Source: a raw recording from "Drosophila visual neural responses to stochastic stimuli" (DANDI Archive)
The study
The authors image neurons of the motion-detection circuit in the optic lobe of living fruit flies during visual stimulation. T4 cells (light edges) and T5 cells (dark edges) are direction-selective. Ion channel expression is altered in single cell types to ask how input timing relates to the speed tuning of motion detection.

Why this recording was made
It is one of many, from control and manipulated flies. This female is, by its label (T4T5_GC6f_Tm3), a genetic control: Tm3 driver, no manipulation. Two-photon imaging (930 nm) shows T4 and T5 neurons with GCaMP6f, brighter when calcium rises. Left: fluorescence, fixed contrast. Right: dF/F against each pixel's 25th percentile in the clip, -54% (black) to +633.5% (white), dim pixels damped. The clip covers 0 to 59.69 s in 195 frames, each averaging 4 raw frames (raw 1-780 of 12762), so fast changes are blurred. Times assume 13 Hz; the series header says 3 Hz, taken as an error. Stimulus identity and times, scale and orientation are not stored. Frames appear already motion-corrected, so black margins or jumps may occur; stripes or uniform flicker are probably stray stimulus light. The clip was not chosen for its content and may be uneventful.

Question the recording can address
Does calcium signal in T4 and T5 neurons of this control fly change during the clip, and if so where and when?

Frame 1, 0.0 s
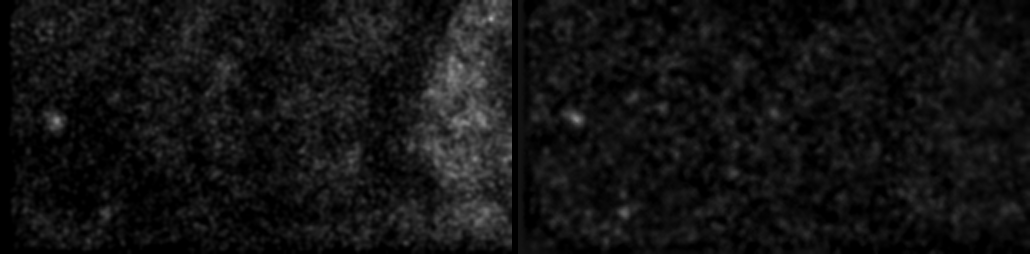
T4 and T5 neurons are the first direction-selective cells in the fly's motion pathway, and at this moment nearly all of those in view are quiet. T4 dendrites in the medulla compare neighbouring points in the visual field for moving light edges, T5 dendrites in the lobula do so for dark edges, and both send axons to the lobula plate, where four layers each represent one motion direction (PMC7069908). From other work, Tm3 is a fast ON input to T4 (PMC7069908); because this fly carries only the Tm3 driver, its T4 and T5 cells should show near-normal responses, against which altered input timing can be judged.

GCaMP6f reports calcium, which rises as these cells depolarise. Resting fluorescence is strongest in a dense, broad mass at one side of the field, probably packed neurites or terminals, but its dF/F is near baseline, so its brightness reflects indicator amount more than activity. The sparser tissue beside it is dim and close to the noise. One small spot at the far side stands out in both fluorescence and dF/F, with a fainter one nearby; since dF/F is taken against a low percentile of the whole clip, this may be a densely labelled terminal or neurite rather than one with raised calcium. Whether a stimulus is on is unknown.

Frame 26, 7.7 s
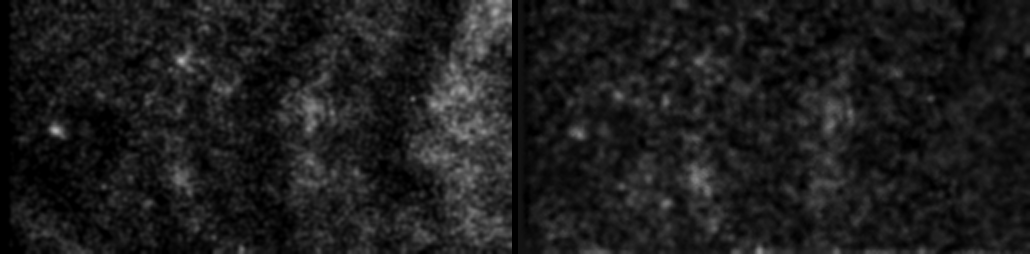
T4 and T5 neurites in the sparser tissue have begun to respond, and the visual display is probably brightening as they do. They stay near baseline until about 7 s, then GCaMP6f brightens in patches along two separated bands: one low in the farther band by 7.4 s, joined by 7.7 s by one midway along the nearer band, in both fluorescence and dF/F. Grouping into bands would suit axon terminals in separate lobula plate layers, where cells sharing a preferred direction end together, but the layers cannot be assigned here.

Under the patches, a faint uniform haze has started to rise from about 7.1 s, by a similar absolute amount in labelled and unlabelled tissue. That is how stray stimulus light behaves, whereas calcium would scale with label, so a stimulus has probably just begun to lighten the scene. The haze raises dF/F most where label is dim, so the dense mass's flat dF/F does not exclude it. The patches exceed the haze and stay local, so calcium has probably risen in several cells.

The small far spot keeps its fluorescence while its dF/F stays low, so it is mostly standing indicator.

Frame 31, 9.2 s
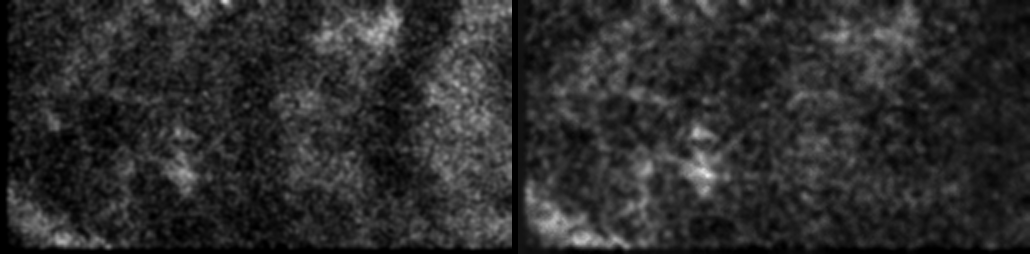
T4 and T5 neurites now show local calcium transients in succession rather than one shared rise, while the display probably keeps brightening. In the band nearer the dense mass, a patch of GCaMP6f signal peaks at about 8.3 s and is roughly half faded by 8.9 s. In the farther band, a compact patch grows from 8.3 s, peaks at 8.9 s in the same place and is dimmer and more spread out by 9.2 s. Tissue in the far lower corner, beyond the farther band, rises more gradually, and the upper end of the nearer band brightens last.

T4 and T5 terminals are retinotopic, so an edge crossing neighbouring receptive fields could produce this staggering, though no consistent direction of spread is visible yet. The uniform haze has reached about half of its later plateau by 9.2 s, which fits light advancing across the display.

Tissue movement is a weaker rival. Single frames jump by a pixel or two, but the edge of the dense mass otherwise stays put and the far spot varies only about as much as it does at rest. The dense mass has not yet risen above the haze.

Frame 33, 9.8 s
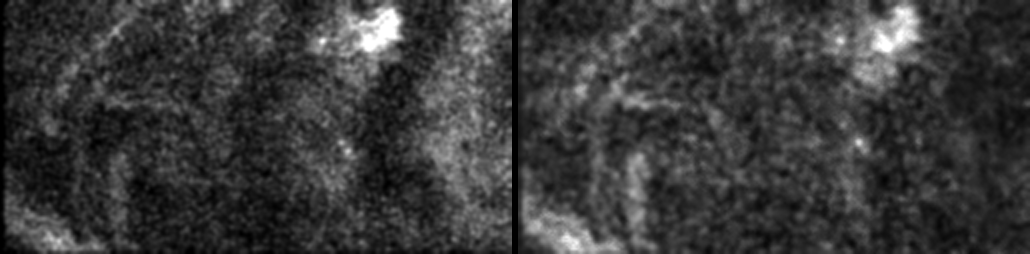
T4 or T5 neurites at the upper end of the nearer band now show the strongest calcium rise so far, as the display probably keeps brightening. GCaMP6f there is modest at 9.2 s, brighter at 9.5 s and intense by 9.8 s in both fluorescence and dF/F, with a weaker rise in adjoining tissue. The patch brightens in place, which favours real calcium entry over tissue sliding into view. Several neighbouring terminals are probably depolarising together, as expected if they share a preferred direction and adjacent receptive fields, but single cells cannot be resolved. A response during brightening would suit T4, the light-edge cell, more than T5.

Meanwhile the compact patch in the farther band has largely faded by 9.5 s, so activity remains staggered. Thin, neurite-like lines and an elongated streak become clearer on the far side as the far-corner tissue peaks. These could be calcium in axons or a small focus shift; the far spot keeps its brightness, which argues against gross defocus.

Beneath the haze, the dense mass has also begun to rise, by roughly 15% at 9.8 s, so it is not silent; its strong resting label and the dF/F scale make the change hard to see.

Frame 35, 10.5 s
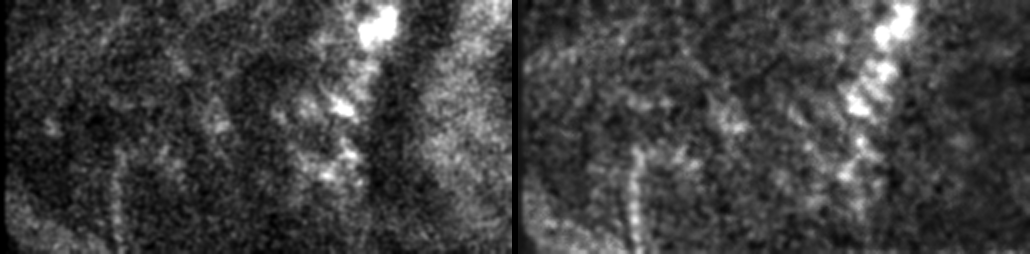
T4 or T5 neurites along the nearer band are being recruited in sequence, extending the response from its upper end toward the middle. The first patch stays intense while tissue just below it brightens by 10.2 s; by 10.5 s a chain of compact GCaMP6f patches runs down the side of the band facing the dense mass, in fluorescence and dF/F, and a mid-level patch rises in the farther band too. Successive sites rise over roughly a second, as an edge crossing adjacent receptive fields would produce in a retinotopic array. This is the clearest sign so far of directional spread. It is not a strict wave, because a small mid-band spot was already active at 9.8 s, ahead of the front. The haze, probably stimulus light, is still climbing, so a light edge driving T4 cells is the likeliest cause.

Beyond the farther band, the elongated streak sharpens into a thin, bent neurite by 10.2 s and stays elevated, while a neighbouring thin process fades by 10.5 s and the far-corner tissue declines. Calcium in axons would explain these changes, though slight focus change is possible. Above the haze, the dense mass is now roughly 30% brighter than before the response, so labelled neurites there are probably responding too.

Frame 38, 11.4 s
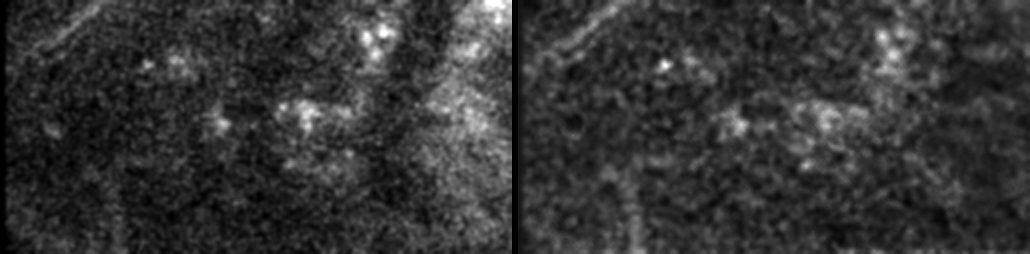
T4 or T5 neurites in the nearer band are now losing calcium, probably as excitation moves on and calcium is cleared. The chain of GCaMP6f patches holds at 10.8 s, thins into small spots by 11.1 s and is clearly weaker by 11.4 s, when the upper cluster and a mid-band cluster still stand well above rest. GCaMP6f can lose its signal within a few hundred milliseconds to a second (PMC5138832 gives a decay rate of 1–5 per second at 20 °C), so this speed fits real clearance.

Recruitment ran from the upper end downward, but the fade is nearly shared: upper and mid-band sites both drop between 10.8 and 11.4 s. The side of the band away from the dense mass and a mid-level patch in the farther band peak late, at about 10.8 s, so activity has also passed between columns of terminals. The haze dips slightly from 10.5 to 11.4 s, perhaps because the display changed.

The dense mass reaches its peak, about half above its resting level once the haze is allowed for, roughly half a second after the upper cluster. Its neurites therefore respond too, with a slower rise. On the far side the bent neurite fades, while a long, thin process grows at the field's edge, from calcium or a focus change.

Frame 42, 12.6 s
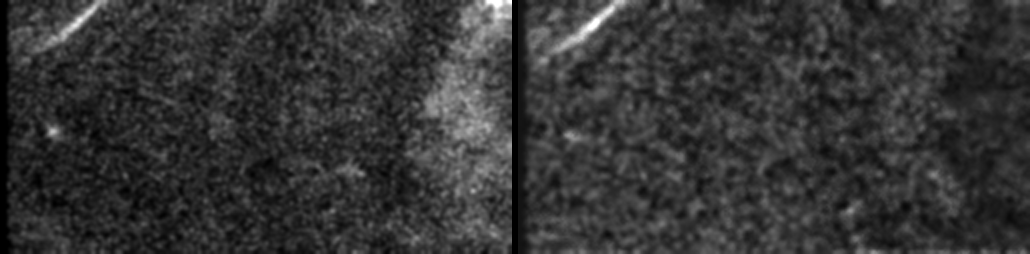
T4 and T5 neurites in the two bands have returned close to their resting calcium, ending the response that began around 7.4 s. Both bands fall together: GCaMP6f patches still clear at 11.4 s are mostly faint blurs by 11.7 s, and little stands out by 12.3 s. A near-simultaneous drop suggests that these cells lost a shared drive, perhaps because the moving edge had passed, leaving calcium extrusion to finish the decay.

The uniform haze does not fall with them; it recovers and climbs toward a plateau, so the display is probably still bright. Cells that respond to motion but not to steady brightness would behave this way, as T4 and T5 are known to do: in control flies they barely respond to full-field flashes (PMC13211874). The dense mass declines more slowly and is still roughly a quarter above rest at 12.6 s.

The thin process at the far edge, by contrast, strengthens, appearing double and faint at 12.3 s and then as a single bright line at 12.6 s. Late calcium in an axon and a small focus change both remain possible; the far spot changes no more than its usual frame-to-frame scatter.

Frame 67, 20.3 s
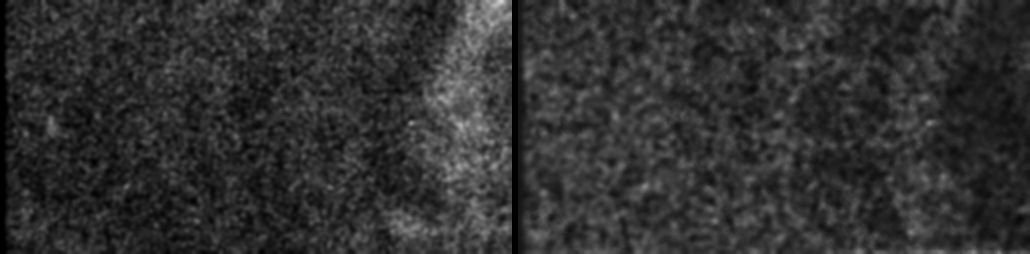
T4 and T5 neurites in both bands stay near resting calcium for almost eight seconds while the scene probably stays bright. From about 13.5 to 19 s the haze holds a plateau that lifts dF/F by about 100% across the dim sparse tissue and about 40% over the dense mass, with no patches above it. This uniform lift is additive and is therefore probably stimulus light, not sustained calcium. Quiet cells under steady light fit motion detectors that ignore constant brightness. By 20.3 s the haze has begun to fall.

Two slower changes occur. The dense mass settles to near rest by about 15 s. The thin process at the far edge dims and looks broken by 13.8 s, is faint by 15.1 s and gone by 16.6 s, too slow for GCaMP6f clearance alone, so lasting calcium or slow drift is needed.

A clump of labelled neurites emerges beside the lower end of the dense mass, clear at 17.8–19.1 s and fainter by 20.3 s, rising to well over twice its earlier brightness above the haze. Local calcium or tissue entering focus could cause this, but the far spot and the mass's edge stay steady, so there is little sign of general drift.

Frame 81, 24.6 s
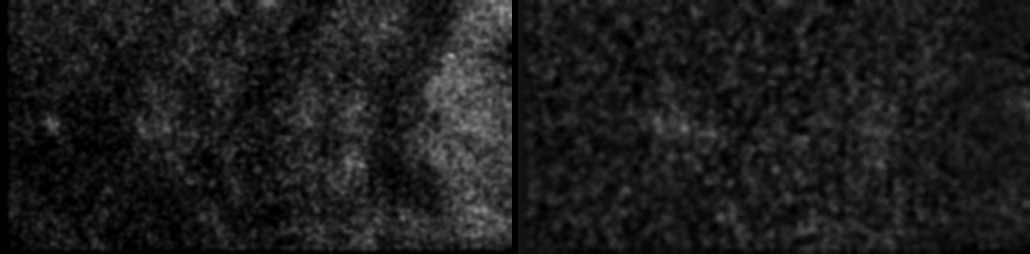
T4 or T5 neurites in both bands respond again, first at the lower end and then midway along, and this time the display is probably darkening. By 20.9 s, compact GCaMP6f patches are intense near the lower edge of each band in fluorescence and dF/F; they fade largely in place through 22.5 s, leaving a faint oblique process beside the farther one. By 23.1 s, new patches stand at matching mid-band positions, the nearer one extending upward by 23.7 s; they weaken by 24.0 s and are nearly gone by 24.6 s.

The haze falls from about 20 s and has lost most of its plateau by 24.6 s, with a pause near 22–23 s between the two sets of patches. Responses during darkening suit T5, the dark-edge cell, as in other flies T4 responds little to dark edges (PMC7069908), but the label does not separate the two. The lower-to-middle shift would fit a dark edge crossing retinotopic terminals.

Fading in place favours calcium over drift. Matched positions suit terminals in two lobula plate layers viewing the same part of space; because layers prefer different directions, co-activation may mean oblique motion. The dense mass, which rose during the brightening, does not do so now.

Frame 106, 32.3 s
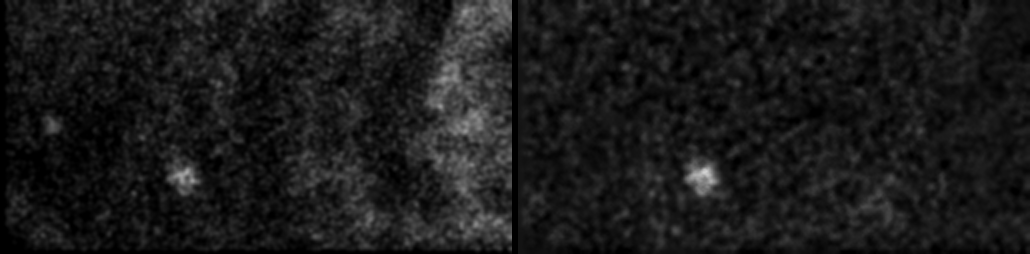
One T4 or T5 terminal, or a tight cluster of them, in the lower part of the farther band shows a strong calcium rise by 32.3 s, after several seconds in which both bands were mostly quiet. GCaMP6f is at baseline there through 31.7 s, then bright at 32.0 s and intense at 32.3 s in a compact patch in both fluorescence and dF/F. The site is where the farther band responded at 8.9 s. The haze has just begun to rise again, after lying at its dark level since about 26 s, so a new brightening of the display has probably triggered the response. Two frames in one place make tissue sliding into view unlikely.

The nearer band shows no comparable patch, unlike the matched pairs seen at 20.9 and 23.1 s. Selective activation of one band would suit motion in the direction preferred by one lobula plate layer.

Earlier in the dark period the farther band's mid-level patch lingers weakly until about 25.5 s. The nearer band then brightens weakly from about 28.3 to 31 s, clearest at 29.2 s, without any change in the haze. This may be minor or spontaneous activity close to noise.

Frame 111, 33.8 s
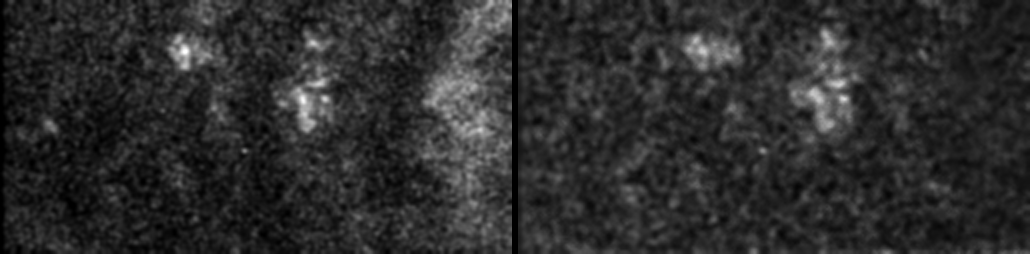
T4 or T5 activity passes from one small site in the farther band to several terminals in the upper parts of both bands, as the display probably brightens again. The lower farther-band patch keeps its calcium elevated in place from 32.0 to 33.2 s and has lost more than half of it by 33.5 s. Lasting over five consecutive frames, it is unlikely to be tissue briefly sliding through focus.

As it fades, GCaMP6f rises faintly in the upper part of both bands at 33.5 s, then strongly by 33.8 s in fluorescence and dF/F: a compact patch in the farther band and a larger cluster of spots in the nearer one. The steady far spot stays in place, so fresh calcium entry is likelier than a focus shift. The haze has by now passed half of its earlier plateau, probably from stimulus light, but these patches far exceed it, and the dense mass also rises slightly above it.

The distant relocation, without activity travelling between sites, suggests that the drive moved to another part of visual space. Response during brightening again favours T4, although T5 cannot be excluded.

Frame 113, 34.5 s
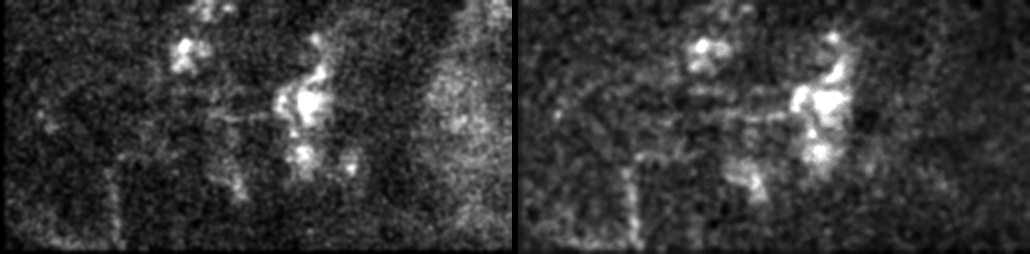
T4 or T5 terminals in the upper nearer band are taking up more calcium, and the response is spreading toward mid-band. GCaMP6f in the main cluster nearly doubles in place from 33.8 to 34.5 s above the haze, in fluorescence and dF/F. A lower extension appears by 34.2 s and a strong separate patch stands below the cluster by 34.5 s. The farther band behaves similarly: its upper patch persists while a mid-to-lower patch, only a haze at 34.2 s, becomes distinct. Parallel recruitment suits retinotopic layers sharing a moving or expanding stimulus, probably a brightening one because the haze keeps rising.

This time the nearer band responds on its side away from the dense mass, whereas at 10.2–10.8 s the side facing the mass was strongest; a spot there joins only at 34.5 s. Different columns of terminals are therefore favoured, as expected if two layers with different preferred directions make up the band and the motion has changed.

Thin processes appear again, including the bent neurite beyond the farther band, which stood in the same place at 10.2 s. Recurrence at the same stage of a brightening points to calcium in axons more than to chance focus drift, and the far spot keeps its brightness.

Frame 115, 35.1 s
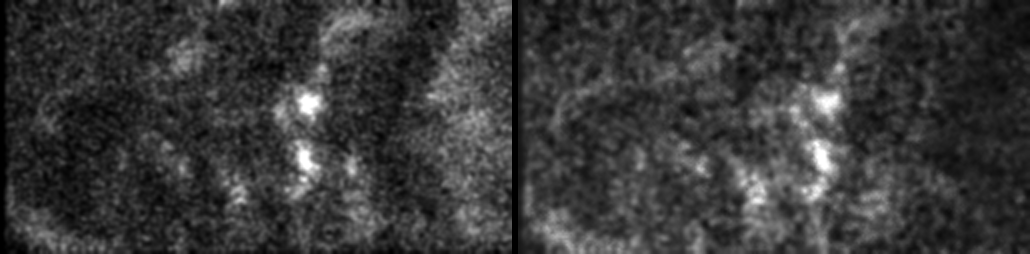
T4 or T5 activity shifts down both bands, with upper terminals losing calcium while mid-band ones peak and then begin to decline. In the nearer band, GCaMP6f at the top of the upper cluster fades to haze by 34.8 s, leaving a shrinking bright core, while the separate lower patch peaks at 34.8 s and lengthens toward the lower end. In the farther band, the upper patch weakens as the lower patch peaks at the same moment. By 35.1 s all these sites are weaker in fluorescence and dF/F, though the nearer band's core and lower patch remain clearly elevated, and the band's lowest end is beginning to rise.

This parallel, ordered shift strengthens the case for a stimulus, probably a light edge, moving across retinotopic terminals in more than one layer. The haze reaches about nine tenths of its plateau in the same interval.

Thin processes blur and vanish, diffuse arcs appear near the upper nearer band, and the far-corner tissue brightens, as it did around 9.5 s. Some focus change may contribute, but the mass's edge barely moves and sites rise and fall in turn, which calcium explains better than a shared defocus.

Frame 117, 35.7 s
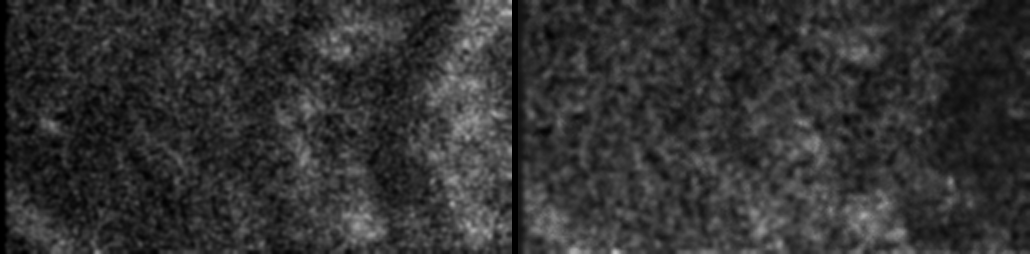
T4 and T5 terminals in most of both bands are losing calcium quickly, while the last site to be recruited, at the lowest end of the nearer band, peaks as the others fall. In the nearer band, the upper core loses more than half of its GCaMP6f signal by 35.4 s, while the patch below it lingers as a weaker curved streak; by 35.7 s only faint traces remain at both. The farther band's patches are mostly haze by 35.4 s and have merged into background by 35.7 s.

The lowest nearer-band patch brightens in fluorescence and dF/F to a peak at 35.4 s and is still strong at 35.7 s. It lies where the band responded at 20.9 s. Coming after the upper and middle sites, it extends the downward sweep, as a moving edge would across a retinotopic array; this order spans about two seconds, from the upper patches at 33.5 s.

The half-second fall elsewhere is plausible for GCaMP6f clearance. The haze stays near its plateau, so the drive has probably passed on rather than the light going off. The far spot stays visible throughout, so blurring is unlikely to explain the loss.

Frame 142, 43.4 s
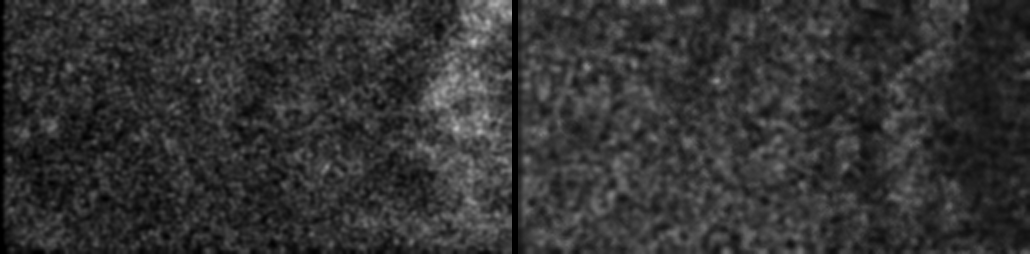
T4 and T5 terminals end their response at the lowest part of the tissue and then stay quiet while the scene probably remains bright. From 36.6 to 37.2 s GCaMP6f is raised in several lower patches, beside the dense mass, in the lower nearer band and in a compact spot at the field's lower edge. The edge spot is present in several successive frames, so it is probably a calcium rise in a few neurites and the tail of the downward sweep that reached the nearer band's lower end at 35.4 s, although movement at the border may contribute.

The clump beside the lower dense mass is a separate structure: it brightens from about 36.3 s, peaks near 38 s and is back near rest soon after 39.4 s, much as it did at 17.8–19.1 s. It more than doubles above the haze. Calcium or labelled tissue entering focus could each explain it, but the dense mass itself does not shift.

From 39.4 s no clear response appears. The haze holds its plateau until about 43.4 s, as in the quiet bright period from 13.5 to 19 s, so steady light again leaves these motion detectors near baseline.

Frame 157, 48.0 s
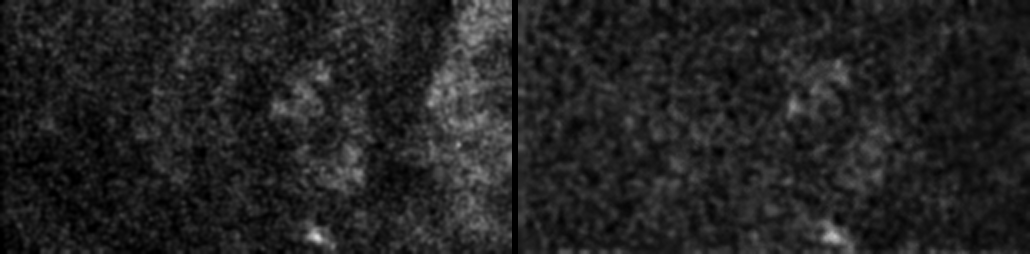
T4 or T5 terminals in the nearer band respond again after about ten seconds with little band activity, as the display probably darkens, and the activity then shifts toward the lower edge of the tissue. The haze falls from about 43.7 s and pauses near half of its plateau at 46–47.4 s. One compact GCaMP6f patch appears at 46.5 s on the nearer band's side away from the dense mass, and by 47.4 s a cluster of spots surrounds that site, with another patch lower down, nearer the mass. A spot at the lower edge, faint at 47.4 s, is the strongest by 47.7 s; all are weaker at 48.0 s.

This upper-to-lower order over more than a second fits neighbouring retinotopic terminals driven in turn. Earlier, during the darkening at 20.9–23.7 s, activity ran the other way, so the motion direction has probably changed. Response during darkening again suits T5, though T4 cannot be excluded.

The farther band brightens only weakly. Its lower patch at 47.4 s lies on a thin stripe crossing both bands, probably scan-time movement or stray light, so co-activation is uncertain. The far spot has been dimming slowly for many seconds rather than vanishing, so focus loss is not evident.

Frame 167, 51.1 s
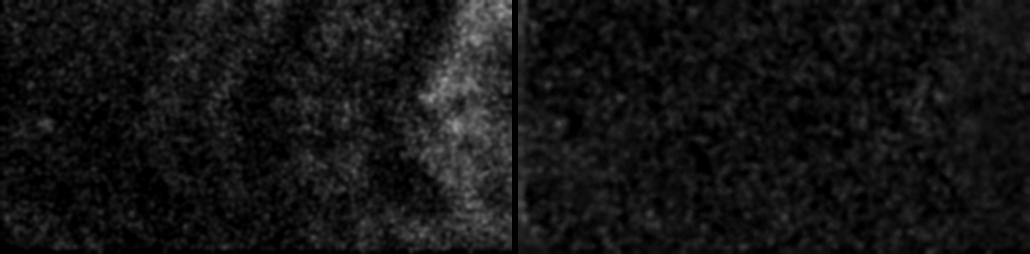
T4 and T5 terminals lose their calcium as the display probably finishes darkening, ending the response that began near 46.5 s. The nearer band's upper cluster is down to haze in GCaMP6f fluorescence and dF/F by 48.6 s, whereas its lower patch and the lower-edge spot, which joined last, fade more slowly and stay slightly raised until about 49.5 s. The upper-first fade follows the downward order of recruitment, as expected if a moving edge leaves upper receptive fields first and calcium clearance follows. The background haze falls to its dark level by about 50.5 s, and both bands then stay close to baseline.

The far spot remains faintly visible, so there is no sign that focus shaped the rise and the fall.

Two small changes follow. A compact spot near the lower end of the farther band is weakly raised at 48.9 s and fainter at 49.5 s, perhaps a minor response. A thin oblique process then appears toward the far lower edge at 50.2 s, persists at 50.5 s and is gone by 51.1 s. It could be an axon with briefly raised calcium or one crossing the focal plane.

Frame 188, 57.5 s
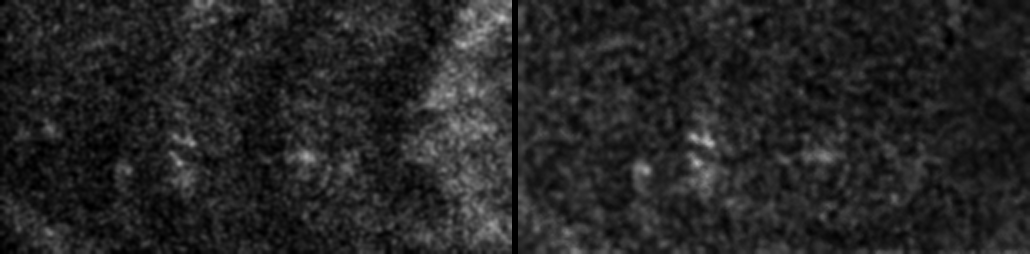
T4 or T5 terminals in the farther band respond strongly after about five quiet seconds in the dark, and activity climbs that band before the nearer one joins. Both bands stay near baseline through 55.7 s. GCaMP6f first rises at the band's lower edge at 56.0 s, then a little higher at 56.3 s, and by 56.6–56.9 s it is intense in a compact lower patch, in fluorescence and dF/F, while the nearer band stays quiet. This patch is the site that led at 32.0 s. By 57.5 s it has faded to under half, weaker spots stand above it, and a modest patch appears in the nearer band at a similar level, so a second layer has probably joined.

The haze begins to rise at about 55.5 s and has reached nearly half of its earlier plateau by 57.5 s, so the display is probably brightening for a third time, and a light edge driving T4 is the likeliest cause. The upward order spans six frames and opposes the downward shift near 35 s; stimulus position or direction therefore probably varies, or successive sites lie in different layers.

The far spot remains faintly visible, arguing against gross focus loss.

